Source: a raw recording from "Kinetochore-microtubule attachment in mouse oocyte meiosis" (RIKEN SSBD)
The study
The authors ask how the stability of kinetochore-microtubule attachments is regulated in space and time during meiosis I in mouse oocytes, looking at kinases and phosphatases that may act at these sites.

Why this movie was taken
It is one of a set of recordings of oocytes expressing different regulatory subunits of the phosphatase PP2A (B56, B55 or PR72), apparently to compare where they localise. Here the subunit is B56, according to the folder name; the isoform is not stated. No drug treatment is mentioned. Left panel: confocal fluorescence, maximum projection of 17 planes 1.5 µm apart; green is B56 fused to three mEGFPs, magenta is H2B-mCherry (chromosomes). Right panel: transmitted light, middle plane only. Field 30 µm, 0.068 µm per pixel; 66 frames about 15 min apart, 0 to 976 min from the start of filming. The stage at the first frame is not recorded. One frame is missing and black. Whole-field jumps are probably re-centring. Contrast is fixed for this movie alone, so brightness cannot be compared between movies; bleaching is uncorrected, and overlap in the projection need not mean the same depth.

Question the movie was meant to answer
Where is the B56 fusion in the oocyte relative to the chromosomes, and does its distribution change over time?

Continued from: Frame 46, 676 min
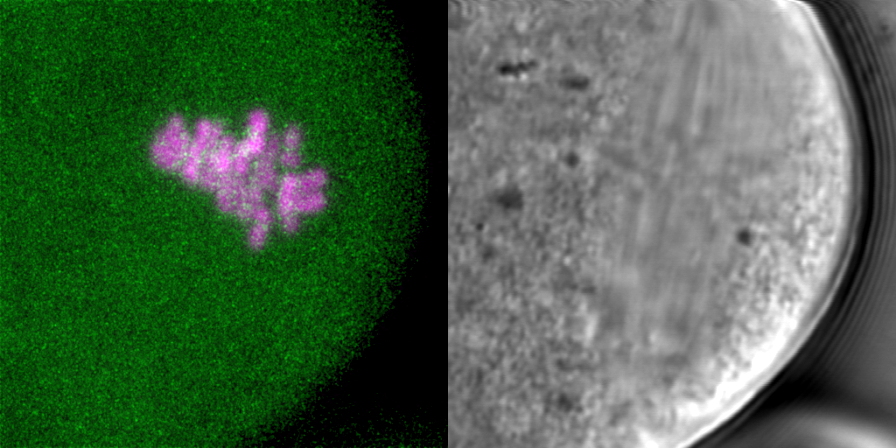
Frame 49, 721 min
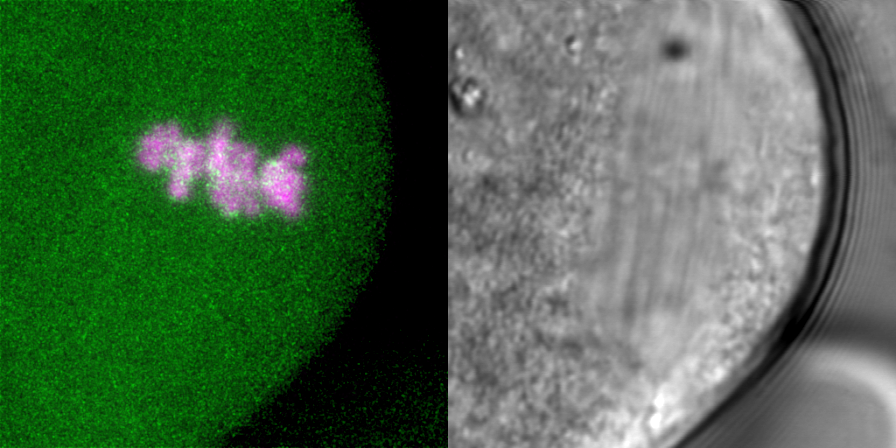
The oocyte is holding its dyads on the metaphase II spindle and has tightened their alignment, with no sign of anaphase. The poleward strays of 676 min have rejoined the group, and by 721 min the band is still about 11–12 µm long but its overall spread along the spindle axis has fallen from about 9 to 6 µm. The path is uneven: at 691 min parallel rods form two staggered tiers with gaps, but these close by 706 min, so they were not separating chromatid sets. Bi-oriented kinetochores adjusting under balanced pulling probably explain this, though tilt contributes. Persistent spindle streaks crossing the band fit a stable bipolar spindle and metaphase II arrest, not yet proven.

B56-3mEGFP is now clearly enriched on the dyads, about 40% above the neighbouring cytoplasm, the result of a gradual rise since about 541 min. The signal is patchy: around ten foci stand clear of noise at 706 min, the brightest a compact spot between two dyads. Local binding is therefore well supported. A patchy pool within the chromosome mass fits centromeres or kinetochores crowded together at the plate, but the foci are not resolved into sister pairs.

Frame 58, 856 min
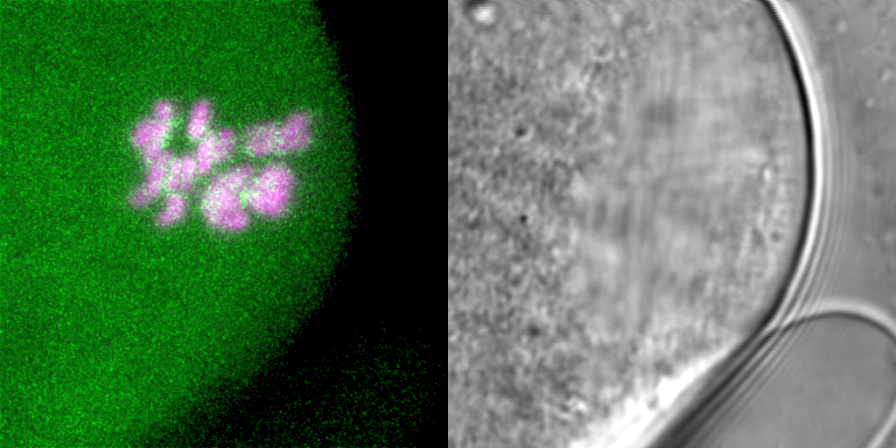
The oocyte loses the compact metaphase II alignment of 721 min almost at once, so that tightening was transient rather than the start of a settled plate. By 736 min dyads project toward both poles and the spread along the spindle axis is back to about 10 µm. One dyad keeps straying toward the pole farther from the polar body: it touches the band again at 766 min, lies about 6 µm from the band's centre at 781 min, closes in by 811 min and stays detached, shifted toward the cortex, at 826 and 841 min. It is probably one dyad repeatedly caught and lost. By 856 min it is no longer separate and the whole set has loosened, with a chromosome-free hole on the inner side and two tiers toward the cortex.

Unstable attachments probably drove the stray; spindle tilt could contribute to the later opening. Anaphase is unlikely, because the inner dyads still bridge both tiers, but cohesion loss cannot be excluded. Spindle streaks fade, though focus also changed.

B56-3mEGFP stays enriched on the dyads, 30 to 50% above the adjacent cytoplasm, with many local foci. The stray carries a similar excess, so displacement from the plate does not visibly strip it of B56, and an aligned or tensioned position is not needed to hold it.

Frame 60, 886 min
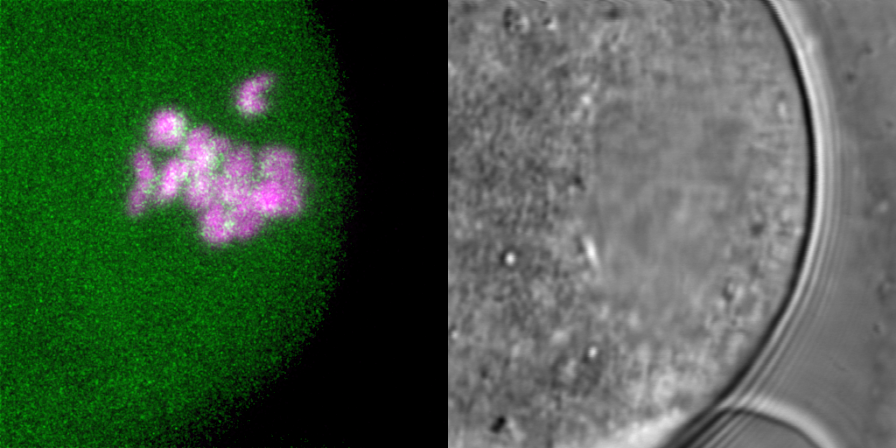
The oocyte has regrouped most of its dyads while failing to keep one aligned, so the loosening at 856 min was reversible and anaphase looks still less likely. By 871 min the inner hole and the gap between the cortical tiers have closed. A dyad projecting toward the polar body side then is no longer distinct by 886 min, probably because it rejoined the group. On the opposite side, one small body lies about 5–6 µm from the band's centre in both frames, and by 886 min it is bent into a crescent. It covers about 4 µm², similar to the isolated dyads seen at 526 to 541 min, so it is more likely a whole dyad, attached to only one pole or with opened arms, than a single chromatid. It may be the stray followed up to 841 min.

B56-3mEGFP remains about 45% above the neighbouring cytoplasm over the main set, and the stray carries nearly the same excess, with its own bright patch. B56 is therefore held by aligned and unaligned dyads alike. The foci within the set are numerous and shift between frames; centromeres are a likely site, but kinetochores are not identified.

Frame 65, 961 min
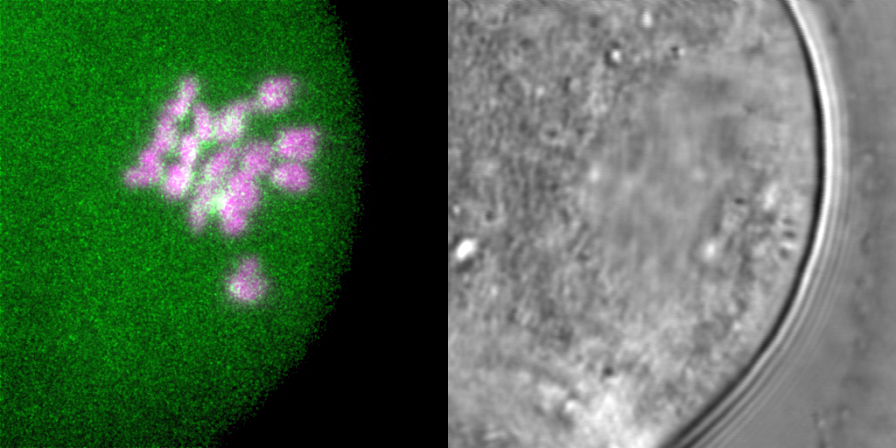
The oocyte is losing metaphase II alignment again, now toward both spindle poles, so the regrouping at 886 min was transient. At 901 min two bodies leave the band on the polar body side. One is no longer distinct by 916 min, probably recaptured, while the other is joined to the band by a thin chain of chromatin, stands alone by 931 min and lies nearly 9 µm from the band's centre by 961 min. The crescent stray persists on the opposite side; other bodies now reach out beside it, and the main set spans about 10 µm along the axis.

Unstable or single-pole attachments probably explain the strays; turning of the spindle could add to the spread of the main set. The gap between tiers at 931 min is bridged by 946 min, which argues against synchronous anaphase, though premature separation of some sisters remains possible.

B56-3mEGFP stays 40 to 50% above adjacent cytoplasm over the set, and by 961 min about twenty foci stand clear of noise, one of the brightest near the band's polar body-side edge. Both strays carry it too: the crescent about as strongly as the main set, the lone body less, at 20 to 30% above its surroundings. Multiple foci fit centromeric or kinetochore pools on many dyads, though none is resolved as a sister pair.

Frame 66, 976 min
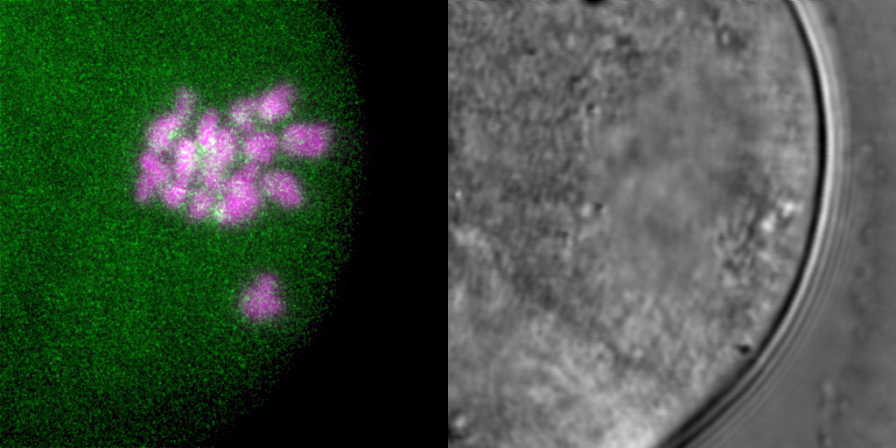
The oocyte is partly regrouping its main set of dyads, but has not recovered the lone body on the polar body side. The main set shortens along the spindle axis from about 10 to 9 µm, while the gap to that body roughly doubles to nearly 4 µm. It now lies nearly 10 µm from the set's centre, with no chromatin link visible. Bi-oriented dyads are probably being pulled back while the stray remains attached to one pole or unattached. Its area, about 5 µm², matches a whole dyad better than a separated chromatid. The oocyte shows no two-set separation, so anaphase II has not visibly begun by the end.

B56-3mEGFP dims in chromosomes and cytoplasm together, and the main set keeps an excess of about 45%, so this is not release. The lone body still carries a smaller excess, about a fifth to a third above its surroundings. Across the movie, B56 is mostly cytoplasmic, with its brightest accumulation at the meiosis I midzone and midbody; a few specks appear on bivalents late in meiosis I, and a stronger, patchy chromosome-associated pool builds up through meiosis II. Its probable home is the centromere or kinetochore, which no marker here confirms.

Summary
The oocyte completes meiosis I and enters meiosis II, using spindle microtubules to align and separate its chromosomes. PP2A-B56 is known from other work to stabilise kinetochore attachments by opposing Aurora B/C phosphorylation and to protect centromeric cohesin; this movie does not test those functions.

At 0 min the nucleus is intact and largely excludes B56. By 30 min nuclear envelope breakdown has occurred, and B56 already fills the former nuclear region. The chromatin resolves into bivalents by 90 min. They stretch along a bipolar spindle from 180 to 225 min and congress unevenly until 360 min. The homologues have separated by 375 min and a polar body is forming by 390 min. B56 gathers at the presumed midzone, which compacts into a bright midbody by 480 min.

The oocyte's chromosomes stay condensed and scattered at 496 min, then form a loose metaphase II-like band by 631 min, tightest at 721 min. B56 builds up on them meanwhile. Alignment loosens from 736 min and only partly recovers. By 976 min one body lies nearly 10 µm from the set, without visible anaphase II.

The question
The movie largely answers this. B56 is mostly cytoplasmic, and its distribution changes in four steps: exclusion from the nucleus (0 min); mixing with the chromosome region (30 min); concentration at the presumed midzone and midbody after anaphase I (390 to 556 min); and progressive enrichment on the oocyte's chromosomes in meiosis II.

In meiosis I, signal over the chromosomes equals that beside them, but a few specks at bivalent ends and edges rise above noise, peaking at 330 min and gone from the polar body set by 390 min. In meiosis II the excess over adjacent cytoplasm grows from near zero (511 min) to about 15% (601 min) and 40% (721 min), then stays near 30 to 50%, with many local foci. Polar body chromosomes at 571 min and meiosis I chromosomes show no such excess, so channel leakage is unlikely. Recordings of B55 and PR72 sampled here show none either. Among the other B56 oocytes, one shows strong foci on bivalents and dyads, while two show little, so expression or isoform may matter. Centromeres or kinetochores are the likely site; no marker or resolved sister pairs prove it.

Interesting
1. B56 loads onto the chromosomes far more in meiosis II than in meiosis I, and misaligned dyads also carry it. I am confident of the rise, less of the site. It could reflect shugoshin- or BubR1-dependent recruitment, or simply rising expression. SGO2, BubR1 and CENP-C co-labelling in single planes, plus B56 mutants unable to bind LxxIxE motifs or shugoshin, would separate these.

2. The polar body's cytoplasmic B56 equals the oocyte's at 496 min but falls to less than half by 526 min, while a midbody ring stays on its side of a signal-poor gap. Polar body B56 also fades in another B56 oocyte. The bridge has probably sealed, but depth and protein loss contribute uncertainly. Photobleaching across the bridge with membrane and tubulin labels would test this.

3. Metaphase II alignment repeatedly loosens (736, 781, 856 and 961 min). In the B56 oocyte with strong foci the plate also opens late, so imaging stress, culture or spindle turning may contribute, alongside unstable attachments or B56 overexpression. The strays are the size of whole dyads. Tubulin and kinetochore labels, chromosome spreads, and controls without B56 or with less illumination would separate these.

